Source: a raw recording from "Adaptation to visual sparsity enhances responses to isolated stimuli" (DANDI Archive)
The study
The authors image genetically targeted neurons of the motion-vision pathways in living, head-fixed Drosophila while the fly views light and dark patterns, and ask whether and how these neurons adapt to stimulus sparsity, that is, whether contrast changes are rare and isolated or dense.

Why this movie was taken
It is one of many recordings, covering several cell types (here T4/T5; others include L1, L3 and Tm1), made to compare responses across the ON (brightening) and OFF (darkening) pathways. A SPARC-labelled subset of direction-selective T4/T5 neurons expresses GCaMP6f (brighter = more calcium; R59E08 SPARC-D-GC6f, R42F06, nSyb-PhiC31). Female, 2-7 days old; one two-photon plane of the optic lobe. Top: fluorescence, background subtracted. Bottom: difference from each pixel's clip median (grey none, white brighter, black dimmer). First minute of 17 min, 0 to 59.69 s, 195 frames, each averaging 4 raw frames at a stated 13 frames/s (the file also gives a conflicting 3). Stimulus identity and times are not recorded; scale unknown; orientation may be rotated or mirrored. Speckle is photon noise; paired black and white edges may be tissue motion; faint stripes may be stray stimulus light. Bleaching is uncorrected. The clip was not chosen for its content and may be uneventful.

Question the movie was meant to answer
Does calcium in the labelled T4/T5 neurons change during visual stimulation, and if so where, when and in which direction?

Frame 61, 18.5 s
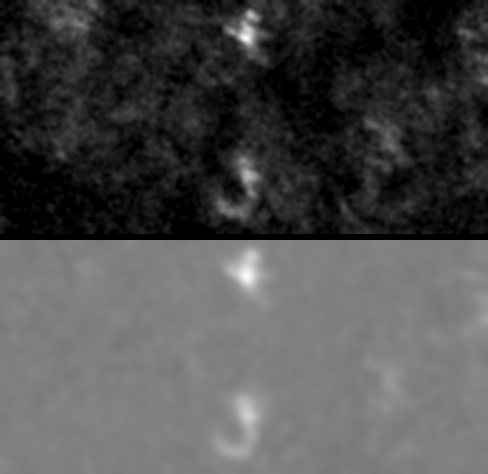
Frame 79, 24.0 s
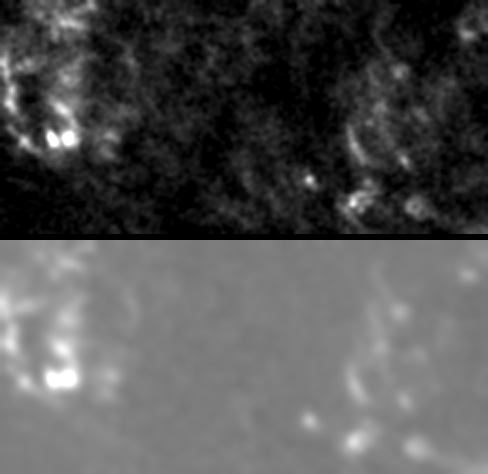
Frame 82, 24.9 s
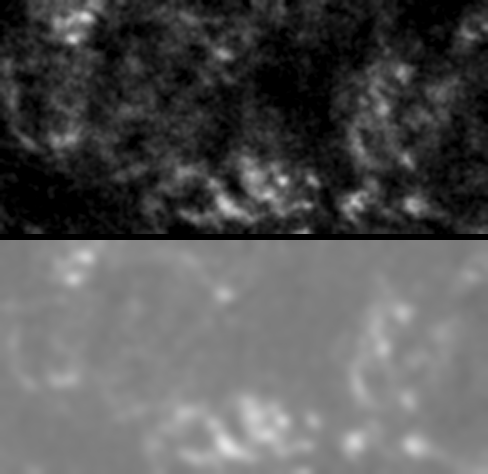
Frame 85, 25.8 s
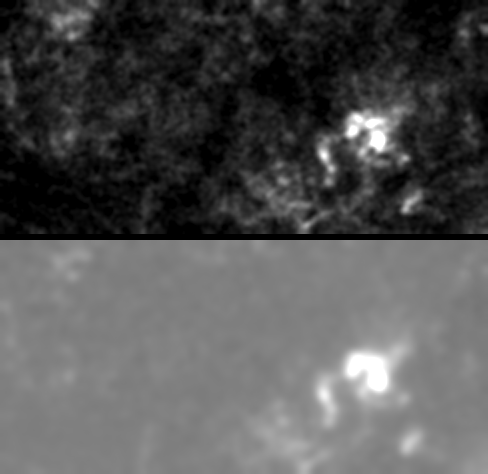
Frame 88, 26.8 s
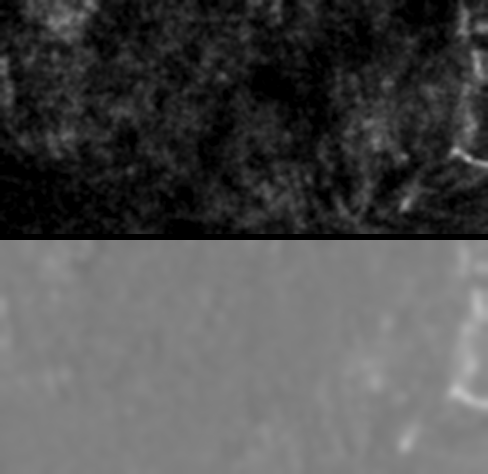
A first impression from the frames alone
A slow calcium response fills the interval after the first sweep of each direction, and its two sites swap dominance. Seen: both sites rise after the first forward sweep (about 16.6 to 23 s) and again after the first reversed sweep (about 36.3 to 44.6 s). Both end shortly before the second sweep of that direction, and neither rises after a second sweep. The patch is clearly stronger at 20.3 s, while at 44.3 s the hook is the stronger one, so the two sites share timing but not gain. Known: T4/T5 are usually described as responding to moving contrast, not holding calcium for 6 to 8 s. Guess: if the paired sweeps are edges of opposite polarity, the first edge leaves the screen at a new brightness until the second restores it, and these neurites may carry a tonic luminance signal. Slow orthogonal motion or a non-T4/T5 cell labelled by SPARC would also fit. The changed ratio argues for two cells or two separately driven compartments, unless focus changed.

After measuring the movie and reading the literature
Two motion-neuron sites stay active between moving edges
In one of three flies, one pair of spots of T4/T5-line neurites raised its calcium for about 7 to 9 seconds in 2 of 2 periods when stray light suggests a brighter screen, but the strength varied about two-fold, a second fly had as many such spots in dimmer periods, and the cause is untested.

What cannot be tested comes first: there is no stimulus log, z-stack, behaviour or later cycle in hand, so the cause is open, and the claim rests on two events at one pair of sites in one fly.

Four calcium fronts cross the arbors near 12-14, 24-26, 33-36 and 46-48 s; the first two run left to right, the last two right to left. After the first and third, a compact patch and a hooked neurite rise together: patch about 15-16 to 23.4 s and 36.3 to 44.9 s, hook 16.3 to 23.7 and 36.6 to 44.9 s. The shape repeats (r 0.99, 0.97). In a grid of 760 blocks, 15 fill both holds and no other, all on these two sites. Averaging four raw frames (0.3 s) cannot make a plateau of seconds, and per-frame background subtraction or the median difference cannot make compact neurites. Showing only the first minute limits the count to two; display clipping underestimates the patch peak.

Two parts of the observation fail. The hook is mildly raised after front 2 (8.3 SD, about 67 raw units). The dominance swap is not a difference between directions: patch over hook is 1.47 and 1.03 over the holds, and moves within each. Axial drift is not excluded as a source of ratio changes.

The guess about screen brightness gets partial support. Photon noise in dim pixels is raised in exactly these two holds in 2 of 3 T4/T5 movies; rec_16123816 does not show it. Equal noise at unequal calcium argues against leaked fluorescence. That the first and third fronts are bright edges is inference. Shifting the traces against the bright periods gives p 0.026 and 0.015, post hoc.

A tonic luminance signal is poorly supported. The lag after the edge differs (about 3 s against 1-2 s), amplitude halves at equal light, and the patch declines before the light does. In rec_16123816, plateau blocks are as common in the other holds (13) as in B and D (10), and only 1 block of 741 fills B and D alone; in the still part of rec_16123770, 6 of 320 fill B only. Light-permitted activity whose gain depends on something else is the best reading, at about even odds.

The nearest work opened is PMC8891015: Mi9 shunts T4 in the dark and stops in light. It supplies a possible route, untested here. What remains as new is a seconds-long calcium plateau at one pair of sites; the source paper could not be read and may contain it.

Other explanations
1. Spontaneous, state-dependent or eye-movement-driven activity in an already excitable arbor: fits changing gain, jagged rise and plateaus in both kinds of hold in rec_16123816; not separable from light-permitted activity; about 20% without any role for light. 
2. Slow orthogonal motion or another unrecorded stimulus in the holds: no travelling front in the kymographs, but one plane may miss it; about 15%. 
3. Chance alignment with two bright holds: rank p 0.015-0.026, post hoc; about 10%. 
4. Focus or tissue motion: shifts at most 0.5 px enlarged. Axial drift cannot be excluded: correlation of static texture with quiet times is 0.958 (left) and 0.829 (right) in D, 0.915 and 0.866 in B, though calcium in the right region can lower it. Drift could change the patch/hook ratio; it hardly makes both sites rise twice; under 5% for the rise. 
5. Stray light itself: rejected, compact neurite shapes. 
A non-T4/T5 cell labelled by SPARC (15-20%) is a question of identity that cuts across these.

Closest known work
Nearest opened: PMC8891015 (passages): Mi9 is active in the dark and stops in light; its glutamate shunts T4, so light releases T4. Same: light sets T4 excitability. Differs: patch-clamp, no seconds-long calcium plateau in the passages read. Left as new: only the plateau itself, in one pair of sites. 
PMC8371135 (opened, passages): Tm9 sustained to OFF, negative to ON, receives L3. Same: sustained luminance-related input to T5. Differs: opposite polarity, input cell. 
PMC8967382 (opened, passages): L1 and L3 carry luminance in sustained components. Differs: lamina cells. 
PMC6917495 (opened, passages): T5 plateau-like depolarization to bar flashes up to 160 ms. Differs: timescale. 
PMC5582866 (opened, no match for the words searched).

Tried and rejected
Mean dim-pixel intensity as a brightness measure: background subtraction removes most of it, replaced by frame noise. 'Only bright holds carry slow signals': rejected by plateau counts in rec_16123816, 13 dim against 10 bright, and by sites active in dimmer holds in the main movie (y186 x461 in E; y22 x466 and y64 x432 in A and again about 26-31 s). Dominance swap between directions: replaced by ratio changes within holds. 'Neither rises after a second sweep': false for the hook in C. Site counts over all of rec_16123770: unusable where bright neurites move, so only its still part was counted.

